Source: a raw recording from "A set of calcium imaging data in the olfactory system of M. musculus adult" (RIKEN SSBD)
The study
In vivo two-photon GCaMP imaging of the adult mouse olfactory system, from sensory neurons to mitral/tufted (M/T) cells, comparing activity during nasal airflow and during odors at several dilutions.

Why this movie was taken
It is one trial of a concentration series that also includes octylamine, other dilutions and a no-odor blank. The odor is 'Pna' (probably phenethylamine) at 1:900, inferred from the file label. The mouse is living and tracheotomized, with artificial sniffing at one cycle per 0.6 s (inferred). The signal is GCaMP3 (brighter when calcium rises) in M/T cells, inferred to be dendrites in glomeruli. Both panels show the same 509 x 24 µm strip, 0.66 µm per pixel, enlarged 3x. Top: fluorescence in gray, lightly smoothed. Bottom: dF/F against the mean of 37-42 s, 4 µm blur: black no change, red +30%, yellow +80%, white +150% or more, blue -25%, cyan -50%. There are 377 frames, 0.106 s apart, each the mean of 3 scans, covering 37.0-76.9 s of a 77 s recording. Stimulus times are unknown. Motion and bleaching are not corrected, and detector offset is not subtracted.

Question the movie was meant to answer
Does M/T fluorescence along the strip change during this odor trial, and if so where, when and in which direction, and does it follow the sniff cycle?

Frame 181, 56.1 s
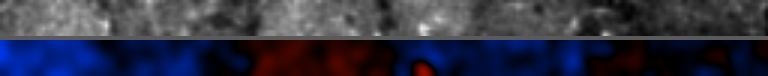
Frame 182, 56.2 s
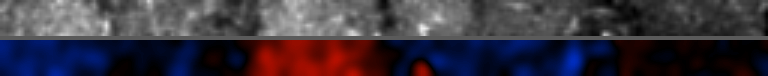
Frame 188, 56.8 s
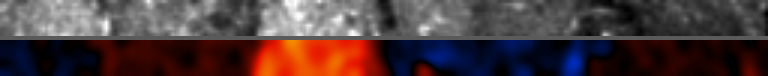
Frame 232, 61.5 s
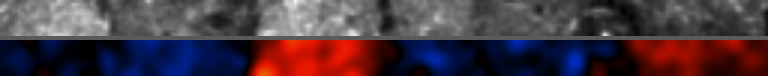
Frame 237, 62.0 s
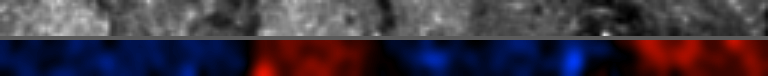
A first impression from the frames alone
Odor moves the third glomerulus from late to early in the sniff. Notes: with airflow alone this patch crests about 0.1 s after the brightest patch; during odor it crests about 0.06 s before it. The 1:300 trial repeats the reversal and the blank lacks it. Established: M/T and receptor-neuron timing within a sniff can depend on odor identity and concentration. Inference: chemical drive reaches threshold earlier than mechanical drive, so one glomerulus may signal air or odor by phase. Cautions: the lead is shorter than one 0.106 s frame, the pre-odor rhythm is only about 1%, and a larger, steeper volley can shift the apparent crest.

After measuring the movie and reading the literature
Odor moves one glomerulus earlier in each sniff
In both trials with one odor, a patch of smell-relay nerve endings that brightens weakly and late in each artificial sniff of plain air brightens strongly and about an eighth of a second or more earlier in the sniff, a kind of effect that a later paper says was already published in 2017.

What could not be tested comes first: no inhalation trace, sensory-axon recording or indicator calibration exists here, so the cause is open. All movies appear to come from one mouse and one field.

In plain airflow the glomeruli in this strip pulse with the artificial sniff, but not together. The third pulses weakly, 103-121 ms after the brightest patch. In 2 of 2 phenethylamine trials it brightens by about 90%, its rhythm grows nine- to elevenfold, and it moves 136 and 152 ms earlier. The pump keeps a steady 0.6 s period, so this holds against an absolute clock. The blank moves 17 ms, not zero, but no reversal; octylamine at 1:2700 doubles this rhythm without moving it.

The first reader's numbers are right. Successive sniffs sample different points of the cycle, so the frame time is not the limit, and averaging three scans offsets air and odor equally. The reader missed that the reference moves too, 35-40 ms later in both trials, which accounts for over half of the 58 ms lead in this movie.

The change looks biological. It starts in the first odor cycles, holds through seven successive sniffs and drifts back at offset. Phase steps at both borders of the glomerulus and motion does not change; clipped pixels do not matter. The steepest rise moves as much as the crest.

The wider rule is weaker. Strongly driven patches advanced in 4 of 4 cases, weakly driven ones in 0 of 3; the rightmost patch brightens by a third in phenethylamine and moves later. Odor identity and response strength cannot be separated. Faster apparent indicator decay could give 61-95 ms, enough for the rightmost patch in octylamine, not for the third glomerulus.

The simplest account is that odor input has its own early phase and swamps the weak airflow signal; subtracting that signal leaves -32 ms. That airflow acts mechanically is inference. The threshold mechanism is not supported: higher dose is slightly earlier for phenethylamine but later for octylamine, one trial each.

This is very probably the subject of the study behind the movie. The record names no paper; the design matches Iwata, Kiyonari and Imai 2017 (title confirmed), which I could not open. The nearest paper I opened, PMC12506969, says it found fixed-phase airflow oscillations and odor-caused phase shifts. The finding is real but not new. What remains is the reference delay, which may be lateral inhibition, slow drift or a weak odor response.

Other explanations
1) Strong responses merely look earlier (indicator nonlinearity or faster apparent decay). About 12%. For: all 4 strong responses advanced, none of 3 weak ones did; GCaMP3 kinetics are unknown here. In a one-pole model, a decay falling from 0.2-1 s to 0.05 s gives 61-95 ms, enough for all of g6's octylamine advance (75, 94 ms). Against, for g3: 136-152 ms exceeds that; the steepest rise moves about 166 ms; doubled rhythm in octylamine 1:2700 without shift; sixfold scaling of the blank's rhythm leaves 57 ms, though that test assumes linearity.
2) Pre-odor g3 rhythm is partly out-of-focus tissue, so not this glomerulus's own air phase. About 8%. Against: g3 is later than both neighbors, so mixing them cannot give it, and phase steps at its borders. Tissue above or below is not excluded.
3) Valve switching alters airflow timing. About 3%: the blank bounds it near -17 ms [-30,-3].
4) Motion, clipping, averaging or noise. Under 2%.
5) Only the reference moved. Rejected as main cause: g3 advances on the absolute clock, though g1 does move 35-40 ms later.
6) Bulb inhibition sets the new phase. Open; a mechanism within the best explanation, not separable here.

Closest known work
Nearest paper opened: PMC12506969 (passages read). It restates the 2017 finding that odor shifts the phase of airflow-driven M/T oscillations; its own topic is airflow discrimination and bulb inhibition. Left as new: only numbers for one glomerulus, and the simultaneous delay of g1.
Iwata et al. 2017, Neuron (no PMC id found; not opened): same result class and probably the same data.
PMC7378796 (passages read): OSN and M/T sniff-locking with GCaMP6f, calcium 75-100 ms behind spikes; cites Iwata for a phase advance with faster artificial airflow. Same rhythm; tests brain state, not odor versus air.
PMC6597857 (passages read): artificial inhalation and M/T latency diversity; clean-air responses rare, so air and odor latencies were not compared.
PMC8059884 (passages read): glutamate and sensory input latencies are glomerulus- and odorant-specific; not an air-to-odor comparison.
PMC12236928 (searched inside for Iwata/mechanosensation, no match; abstract only otherwise): earliest glomeruli in a sniff keep odor identity across concentration; airflow phase not compared in the abstract.

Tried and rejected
Noise: bootstrap over sniffs and 42-frame airflow windows. Clipping: excluded, no change. Sideways motion: about 0.1 px, no change with odor in this movie; in octylamine 1:2700 it doubled to 0.19 px during odor. Pure linear scaling: no shift. Faster indicator decay: at most 61-95 ms in the model tried, too little for g3 but enough for g6 in octylamine. Frame averaging: equal offset in both conditions. Contamination by neighbors: column-wise phase map argues against it. Reference drift alone: absolute sniff clock. No-air period as negative control: rhythm near zero and phases scattered. Withdrawn from my first draft: 'each odor advances the glomerulus it drives', because g6 in the Pna trials moves later. Not possible: unaveraged scans, recorded inhalation, sensory axons.

